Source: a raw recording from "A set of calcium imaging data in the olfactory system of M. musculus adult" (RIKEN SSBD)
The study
In vivo two-photon GCaMP imaging of the adult mouse olfactory system, comparing activity during nasal airflow (natural breathing, artificial sniffing or continuous flow) and during odors. Recordings cover sensory neuron cell bodies, their axon terminals in glomeruli, and mitral/tufted cells.

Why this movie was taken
It is one trial of a series on mechanosensory (airflow) responses and was not chosen for what it shows. It films olfactory sensory neuron cell bodies in the epithelium; the site and an unnamed odor are inferred from the folder name 'OE_odor'. GCaMP variant is not recorded. Artificial sniffing is inferred at one cycle per 0.6 s. Stimulus times are not recorded; odor onset near 49 s is only an inference from signal timing in sampled trials of the series. Both panels show the same 509 x 24 µm strip, 0.66 µm per pixel. Top: fluorescence (gray, fixed contrast, lightly smoothed). Bottom: dF/F against the 42-47 s mean, blurred 3 µm: black no change; red, yellow, white increasing rises (+18, +48, +90% or more); blue, cyan falls (-15, -30%). The 282 frames, 0.106 s apart, each average 3 scans and cover 30.0-59.8 s of a 60 s recording. No motion or bleaching correction; airflow may move the tissue.

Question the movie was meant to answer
Does fluorescence in these cell bodies change during artificial sniffing and around the presumed odor period, and if so where and when?

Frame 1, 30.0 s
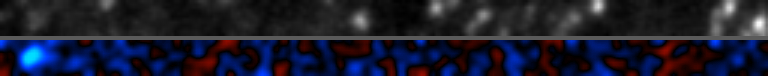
The olfactory sensory neurons here are bipolar cells: each sends a dendrite to the nasal surface, where cilia sample the air, and an axon to a glomerulus in the bulb. From other work, each neuron expresses essentially one odorant receptor, which acts through G-olf and cAMP to open cyclic-nucleotide-gated channels. Calcium enters the cilia, a chloride current adds depolarization, and firing admits calcium into the soma, where GCaMP reports it. Some of these neurons also respond to airflow pressure, apparently through the same cAMP cascade, so the trial asks which cells follow sniffing and which respond to an odor, presumably later.

Right now most of the epithelium sits near its reference calcium level, with only weak, patchy deviations that look like noise. The scattered bright somata need not be active, since resting brightness also depends on how much GCaMP each cell holds. The exception is one roughly cell-sized spot near the end farthest from the brightest somata, about 30% below its own 42–47 s mean. That neuron probably holds less calcium now than during the reference window, so its reference may include activity; tissue displacement could also explain it. A single frame cannot show whether any cell follows the 0.6 s sniff cycle.

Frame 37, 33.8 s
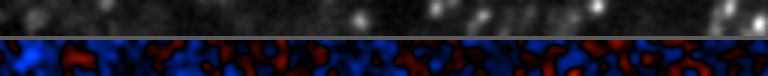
One neuron, the dim soma at the end farthest from the brightest cells, has begun to take up calcium while its neighbours hold steady. It stays about 25–30% below its own 42–47 s mean until roughly 33.3 s, with no recovery, and only then starts to climb, its core reaching about 17% below by 33.8 s. The soma brightens in place, and the strip keeps its alignment to a small fraction of a cell, so drift explains this poorly. In three sister trials of the same field this spot stays at the low level, so the low level is probably this neuron's usual rest and the rise is peculiar to this trial. Spontaneous firing is therefore likelier than a response to the repeated sniffs; mouse sensory neurons vary widely in spontaneous activity [PMC9354957].

The epithelium also rocks under the focal plane about once a second (30.4, 31.4, 32.4 and 33.5 s): dim tissue between somata brightens for 0.1–0.3 s while the isolated mid-strip soma and the bright soma farther along dim together. Opposite changes in neighbouring structures point to movement, not shared calcium entry. The spacing is too long for one 0.6 s sniff and fits slow breathing.

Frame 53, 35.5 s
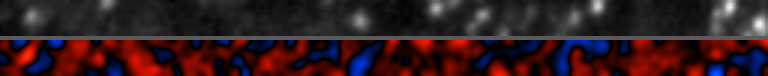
The end neuron completes its calcium climb as the epithelium makes another brief shift under the focal plane. Between 33.8 and 35.1 s the neuron rises from about 15% below its 42–47 s mean to that mean, reaching half its climb near 34.3 s. A rise lasting about 2 s, in one soma, suggests a burst of firing that adds calcium faster than the cell exports it. The other somata show no such change.

The shift at 35.5 s is a different process. Within 0.1–0.2 s fluorescence is modestly higher along most of the strip, mainly in the dim tissue between somata, while the isolated mid-strip soma and the bright soma farther along fall about 10%. The end neuron turns more compact and brighter on its outer side, with a fall beside it. Synchronous calcium entry should brighten the somata themselves; tissue sliding or tilting instead moves some out of focus and brings other structures in. A smaller shift of the same kind passes at 34.6 s, so these movements continue about once a second, as breathing would produce. A weak airflow-driven calcium rise could still lie beneath them.

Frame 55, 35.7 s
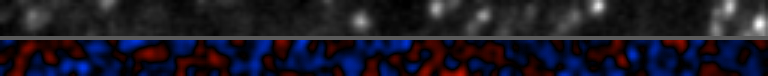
The epithelium is probably settling back into the focal plane, which supports reading the previous moment as a shift of the tissue rather than a shared calcium response. The widespread rise between somata weakens by 35.6 s and is gone by 35.7 s, leaving a patchwork of small rises and falls. Meanwhile the deficit in the isolated mid-strip soma shrinks. The end neuron loses its brief compactness and extra brightness but stays near its 42–47 s mean, so the calcium it gained over the preceding 2 s outlasts the movement.

Calcium leaves a soma through pumps and exchangers, and GCaMP releases it slowly. A true somatic response would usually fade over several hundred milliseconds or more, as the end neuron's sustained level illustrates, and no other soma is left with a clear, lingering rise. The tissue moving and recovering explains both the speed and the opposite changes in bright and dim areas. Similar, mostly weaker shifts came about once a second before this one. That spacing fits the animal's own breathing better than a single twitch or the 0.6 s sniff, though breathing is not recorded.

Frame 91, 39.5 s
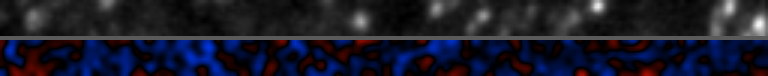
The end neuron holds the calcium it gained, while no other neuron shows a clear transient. It sits about 5–10% above its 42–47 s mean, roughly 30 percentage points above its level at the start, with no sharp onset or decay. Steady firing could hold it there, with entry balancing extrusion. Its position and its neighbours' brightness stay constant, so a change of focal depth is unlikely.

The epithelium keeps rocking about once a second (36.5, 37.3, 38.2 and 39.1 s), each time with brighter dim tissue, a dimmer isolated mid-strip soma and a dimmer bright soma farther along. The shift at 37.3 s is as strong as the one at 35.5 s. Each is over within about 0.1–0.3 s. Intervals of 0.85–1.06 s suggest breathing; anesthetized mice in other work breathe at 0.5–1.5 Hz [PMC7335155], though this animal's state is not recorded.

Averaged over the sniffs so far, a faint ripple of a few percent at the 0.6 s period is also present. It raises dim tissue as it lowers the same bright somata, so airflow probably nudges the tissue as well. A smaller calcium response hidden within it cannot be excluded.

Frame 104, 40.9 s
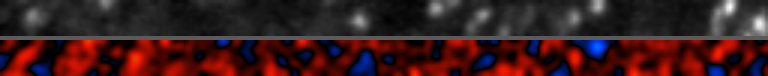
The epithelium shifts under the focal plane again, in the most pronounced of its roughly once-a-second movements so far. A weaker one passes at 40.1 s; between them the neurons only flicker around their reference, while the end neuron keeps its elevated calcium, about 10% above its 42–47 s mean. At 40.9 s, within about 0.1 s, fluorescence rises modestly along nearly the whole strip, mostly in dim tissue between somata. The bright soma farther along dims by about 17%, the isolated mid-strip soma by less, and the end neuron shows a rise on one flank. Synchronous calcium entry should brighten the somata themselves; tissue sliding or tilting would instead move some out of focus and bring fainter structures in.

A weak airflow-driven rise in out-of-focus cells or dendrites could still be mixed in. The regular spacing argues against a chance disturbance and suggests breathing, with some breaths moving the tissue more than others, though no breathing record is available. How quickly the signal now fades will help separate movement from calcium.

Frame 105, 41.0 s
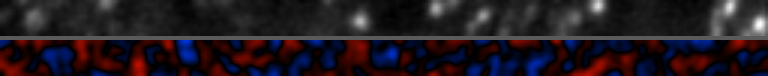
The epithelium has probably slipped back into its usual position, so the 40.9 s event again looks like tissue movement rather than a calcium response shared by many neurons. Within about 0.1 s the strip-wide rise gives way to a weak mosaic of rises and falls. The bright soma that had dimmed most regains nearly all its brightness, the isolated mid-strip soma loses its deficit, and the end neuron becomes broader and dimmer, as it did after 35.5 s.

GCaMP typically takes a few hundred milliseconds or more to let go of calcium, and somatic clearance adds to that, so a real transient should leave a tail. No soma gains one here, although a weak calcium signal hidden beneath the displacement cannot be excluded. The quick return, repeated about once a second so far, suggests the peak of a breath rather than a gasp or twitch. Most neurons probably stayed near rest throughout; the end neuron is the exception, still well above its level at the start.

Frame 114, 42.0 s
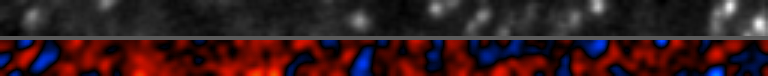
The epithelium jerks under the focal plane once more, again without a shared calcium response in its neurons. From 41.2 to 41.9 s they only flicker near their reference. Then, within about 0.1 s, fluorescence rises along most of the strip, most strongly in the dim tissue between the end neuron and the isolated mid-strip soma. That mid-strip soma and the bright soma farther along dim again, by about 10–12%, while the end neuron becomes more compact, with a rise on its outer flank beside a fall on its inner one. The same cells changing in the same directions suggests the tissue moves along the same path each time.

This event follows the last by 1.1 s, close to the usual spacing of about 0.95 s in this recording. The shifts vary in strength, but few are skipped, which suits breathing. Two sniffs would take 1.2 s, longer than most of the gaps, so airflow is unlikely to set this rhythm, although it may add a smaller push of its own.

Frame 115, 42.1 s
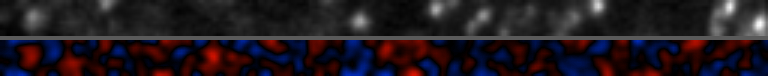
The epithelium has probably dropped back into its resting position, ending the jerk within about 0.1 s and leaving no neuron with a new calcium tail. The broad rise in the dim tissue between the end neuron and the isolated mid-strip soma breaks into a weak mosaic of rises and falls. The bright soma farther along loses most of its deficit, the mid-strip soma keeps only a fainter one, and the end neuron again becomes broader and more diffuse, with its paired rise and fall weaker.

The jerks so far have reversed about this quickly, within one to three steps of 0.1 s. Calcium extrusion and GCaMP unbinding would both have to be unusually fast to clear a shared somatic response in that time, whereas elastic tissue springing back needs no such kinetics. A small calcium change masked by the movement remains possible. The spacing of about 0.95 s makes breathing the likeliest driver, with no record to confirm it.

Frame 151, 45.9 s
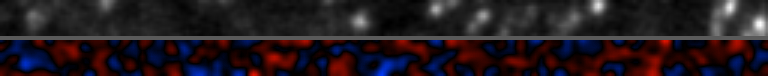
The end neuron has begun to lose calcium, while the other neurons stay near rest and the epithelium keeps moving with its slow rhythm. The neuron sits slightly above its 42–47 s mean until about 44 s, then falls slightly below it by 45.9 s, so extrusion now exceeds entry. Its spontaneous episode has lasted more than 10 s, and because it fills the reference window, the reference for this cell is set high.

Shifts recur at 43.0, 44.0, 44.9 and, weakly, 45.8 s. At 44.0 s the dim tissue again brightens, the isolated mid-strip soma and the bright soma farther along dim, and the end neuron turns more compact, with a rise on its outer flank beside a fall on its inner one. Within 0.1 s the pattern is gone and no soma keeps a tail. The even spacing fits breathing.

The faint 0.6 s ripple continues at a few percent. Dim tissue and bright somata swing in opposite phase, with nearly the same spatial pattern as the slower shifts, as if each sniff pushed the tissue along the same path. No soma shows a sniff-locked calcium change beyond this.

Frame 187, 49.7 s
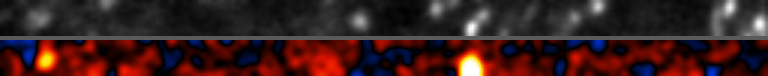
Several olfactory sensory neurons now take up calcium, the first response shared between separate cells in this recording. The lower cell of the close pair, between the isolated mid-strip soma and the bright soma farther along, leads: it starts near 48.7 s, passes +50% at 49.1 s and reaches about +90% by 49.5 s, brightening in place while its partner barely changes. A soma right beside the end neuron, about 7 µm inward, starts near 48.9 s and is near +50% by 49.7 s; a dim cell-sized patch beside the mid-strip soma starts near 49.0 s and is up about 20%. Probably their receptors have bound the odor and cAMP-driven firing admits calcium faster than the somata clear it. Sister trials show the same cells rising at the same time, which fits a timed stimulus, although none is recorded. One-receptor expression would explain the silent neighbours.

The end neuron itself keeps losing calcium, a fall already under way before these rises, so its loss is not odor-evoked suppression. The slow shifts continue at 46.7 and 47.8 s, and the weak strip-wide rise at 49.7 s, with the bright soma dimming, begins another.

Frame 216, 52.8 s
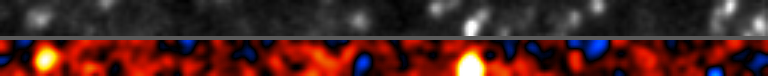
The odor response, if that is what it is, strengthens and spans at least four places in the epithelium. The lower cell of the close pair stays above +90% for the whole 3 s while its partner barely changes. The soma just inward of the end neuron also reaches +90% by about 51 s. The dim patch beside the isolated mid-strip soma climbs to about +40% near 51.6–52.1 s, and a soma half out of view, between the end cells and the next bright soma inward, rises to about +35%. These rises take 2–3 s to peak, so calcium probably builds up over several sniffs as entry outpaces extrusion, though display saturation hides the top of the strongest responses. Different receptor affinities, or different depths in the focal plane, could explain the uneven strength.

The end neuron stays below its 42–47 s mean. That mean includes its own earlier activity, so the deficit shows its return toward rest rather than inhibition or displacement.

At 50.8 and 51.7 s, and most clearly at 52.8 s, diffuse rises with the mid-strip and farther bright somata dimming mark further slow shifts of the tissue.

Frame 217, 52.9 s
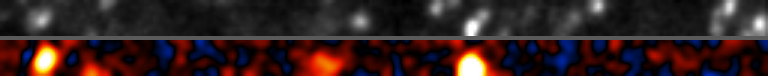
The epithelium has probably slipped back from another slow shift, while the calcium responses of a few olfactory sensory neurons outlast it. Within about 0.1 s the diffuse rise between somata breaks into a weak mosaic, and the isolated mid-strip soma and the bright soma farther along lose most of their deficits.

The lower cell of the close pair stays above +90%, the soma just inward of the end neuron returns to about +90% after a small dip during the shift, and the dim patch beside the mid-strip soma and the half-hidden soma near the end cells both stand at about +30%. Tissue recoil would not leave these local rises in place; continued firing, or slow calcium clearance and GCaMP unbinding, would. The inward soma probably brightens because it returns to focus, not because calcium suddenly enters. The end neuron beside it stays about 6–10% below its mean, only partly masked by the movement and by its neighbour's glow. One step cannot show whether the presumed odor is still driving the responders.

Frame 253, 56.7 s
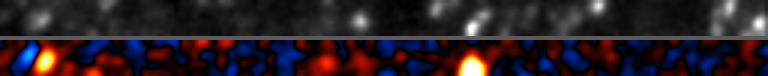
The responding olfactory sensory neurons are slowly losing calcium, so extrusion now exceeds entry. The dim patch beside the isolated mid-strip soma fades from about +30% to +18%, and the soma just inward of the end neuron falls from above +90% to about +70%. The lower cell of the close pair still exceeds +90%, but its rim, where the display is not saturated, has lost about 30% of its rise. The half-hidden soma near the end cells fades least, from about +25–30% to just over +20%. Most other somata show no lasting change.

A decline over almost 4 s is far slower than the 0.1 s recoil of the slow shifts, which continue at 53.8, 54.9 and 56.4 s. The odor may have ended, leaving slow calcium clearance, or it may persist while the neurons adapt; in other work, calcium–calmodulin desensitizes the cyclic-nucleotide-gated channels [PMC7198493]. Without stimulus times, the two cannot be separated.

The end neuron sinks further below its 42–47 s mean, to about 20%, partly because it is still clearing calcium and partly because its responding neighbour spills less light onto it.

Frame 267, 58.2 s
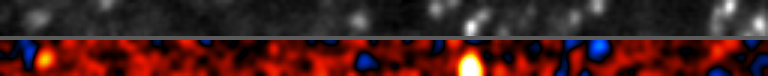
The epithelium shifts again at 58.2 s, while the neuron that responded most strongly still holds calcium. Within about 0.1 s a weak rise spreads through the dim tissue, and the bright soma farther along dims by nearly 20% and the isolated mid-strip soma by about 7%. A fainter diffuse rise near 57.2 s is a smaller shift in the same once-a-second series.

The lower cell of the close pair stays above +90%, about 9.5 s after its rise began, though its unsaturated rim has lost almost half of its rise, so clearance is well under way; its partner stays near reference. The soma just inward of the end neuron declines from about +70% to +50–60% by 58.0 s. Its dip to about +40% at 58.2 s is probably displacement: the end neuron beside it brightens at the same moment, as in earlier shifts, so its deficit briefly halves. The half-hidden soma nearby keeps a modest rise. The dim patch beside the mid-strip soma is now barely separable from the raised background, though it was still about +10% just before the shift.

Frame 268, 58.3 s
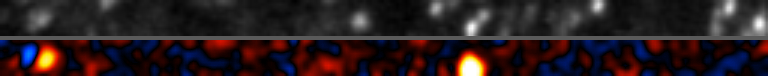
The epithelium has probably recoiled from the 58.2 s shift, uncovering the calcium that a few olfactory sensory neurons still hold. Within about 0.1 s the diffuse rise in the dim tissue breaks into a weak mosaic of rises and falls, and the isolated mid-strip soma and the bright soma farther along lose most of their deficits together.

The lower cell of the close pair remains above +90%, so its calcium outlasts another shift. The soma just inward of the end neuron rebounds to about +55%, its level before the shift, while the end neuron falls back to about 18% below its own mean. Both cells returning together in one step points to displacement, so the drop at 58.2 s was not calcium leaving the inward soma. What remains there is a real, declining calcium response; the end neuron's deficit reflects an active reference window.

The dim patch beside the mid-strip soma again stands out as a weak rise of about 10%, so I was too quick to call it barely separable; the shift's raised background had hidden it. Clearance there is probably still incomplete.

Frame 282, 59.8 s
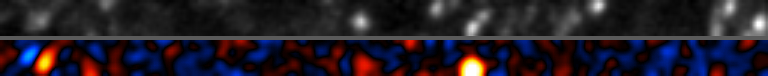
The strongest responder still holds calcium as the recording ends, about 11 s after its rise began. The lower cell of the close pair stays near or above +90% at its core, but its unsaturated rim has lost about half of its peak rise, so extrusion clearly exceeds entry. Its partner remains near reference. The soma just inward of the end neuron weakens to about +45%, and the half-hidden soma nearby keeps about +15–20%. The dim patch beside the isolated mid-strip soma sinks almost into the background. That mid-strip soma sits slightly above reference, by roughly 5–10% between shifts, which is too weak and slow to count as a clear response. The end neuron is about 20% below its mean, nearly back to its level at the start.

At 59.3 s the epithelium shifts once more and recovers by 59.4–59.6 s, 1.1 s after the previous shift. The typical spacing in this recording is just under 1 s, which suits breathing.

Overall, a few neurons changed selectively after about 48.7 s, and one had its own slow episode before that. A 0.6 s ripple exists but behaves like movement; no sniff-locked calcium response could be separated from it.

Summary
Each olfactory sensory neuron essentially expresses one odorant receptor. In other work, odor, and in some neurons airflow pressure, raises cAMP and opens cyclic-nucleotide-gated channels; the resulting firing admits calcium into the soma, where GCaMP reports it. From 30 to about 48.6 s most neurons stayed near rest. One did not: the end neuron took up calcium from about 33.3 s, reached a plateau by 35.5 s, began to decline after about 41 s and was nearly back at its starting level by 59 s. Three sister trials of the same field lack this episode, so it was probably spontaneous. Throughout, the epithelium shifted about once a second, raising fluorescence between somata while the same bright somata dimmed, and each shift reversed within 0.1–0.3 s, too fast for ordinary calcium clearance. From 48.7 s the lower cell of the close pair rose above +90%. A separate soma just inward of the end neuron followed from about 48.9 s and reached +90% by about 51 s. A dim patch beside the mid-strip soma and a soma half out of view peaked at about +35–40%. All four peaked near 52 s, then declined at different rates. Most other neurons showed no lasting change, consistent with selective receptor activation by an odor.

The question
Yes for the presumed odor period. Four places rise between about 48.7 and 50 s, and the same four rise at the same time in three sister trials, so a timed stimulus is likely. Attribution to odor stays inferred, since stimulus times are missing and onset was partly guessed from such signals. At 59.8 s the patch has almost returned to reference, the inward soma is near +45%, and the pair cell keeps about half of its rise. For artificial sniffing, fluorescence does change at the 0.6 s period, but only by a few percent, in phase across dim tissue and some somata and in opposite phase in others, with nearly the same spatial pattern as the slow shifts. That is how airflow moving the tissue would look. Sniff-locked calcium in these somata was not demonstrated; a response smaller than the movement ripple, or smoothed by slow GCaMP, cannot be excluded.

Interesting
1. Two somata about 7 µm apart behave independently: the end neuron has a slow calcium episode of its own, and its inward neighbour responds in the presumed odor period. The end neuron's late deficit is not odor suppression, because its fall began earlier and the 42–47 s reference includes its activity. High confidence for two cells and for the contaminated reference; spontaneous firing is the likely cause, since it occurs in one trial of four. Test: record many odor-free trials and ask how often single neurons show such episodes, with and without airflow.

2. The responders clear at different rates: by the end the dim patch keeps about a tenth to a fifth of its peak, the inward soma about 40%, and the pair cell about half. Receptor affinity, adaptation or calcium extrusion could explain this, as could saturation of GCaMP in the strongest cell. The difference is fairly certain, its cause is not. Test: log odor timing, vary concentration and duration, and compare decay after depolarization that bypasses the receptor.

3. The slow shifts are probably breathing. Their median spacing is 0.95 s here and 1.06–1.17 s in the sister trials, while the sniff ripple stays near 0.6 s, so the two rhythms are separate; anesthetized mice in other work breathe at 0.5–1.5 Hz [PMC7335155]. Movement is nearly certain, its source likely. Test: record chest movement and nasal pressure, and pause the artificial sniffing.

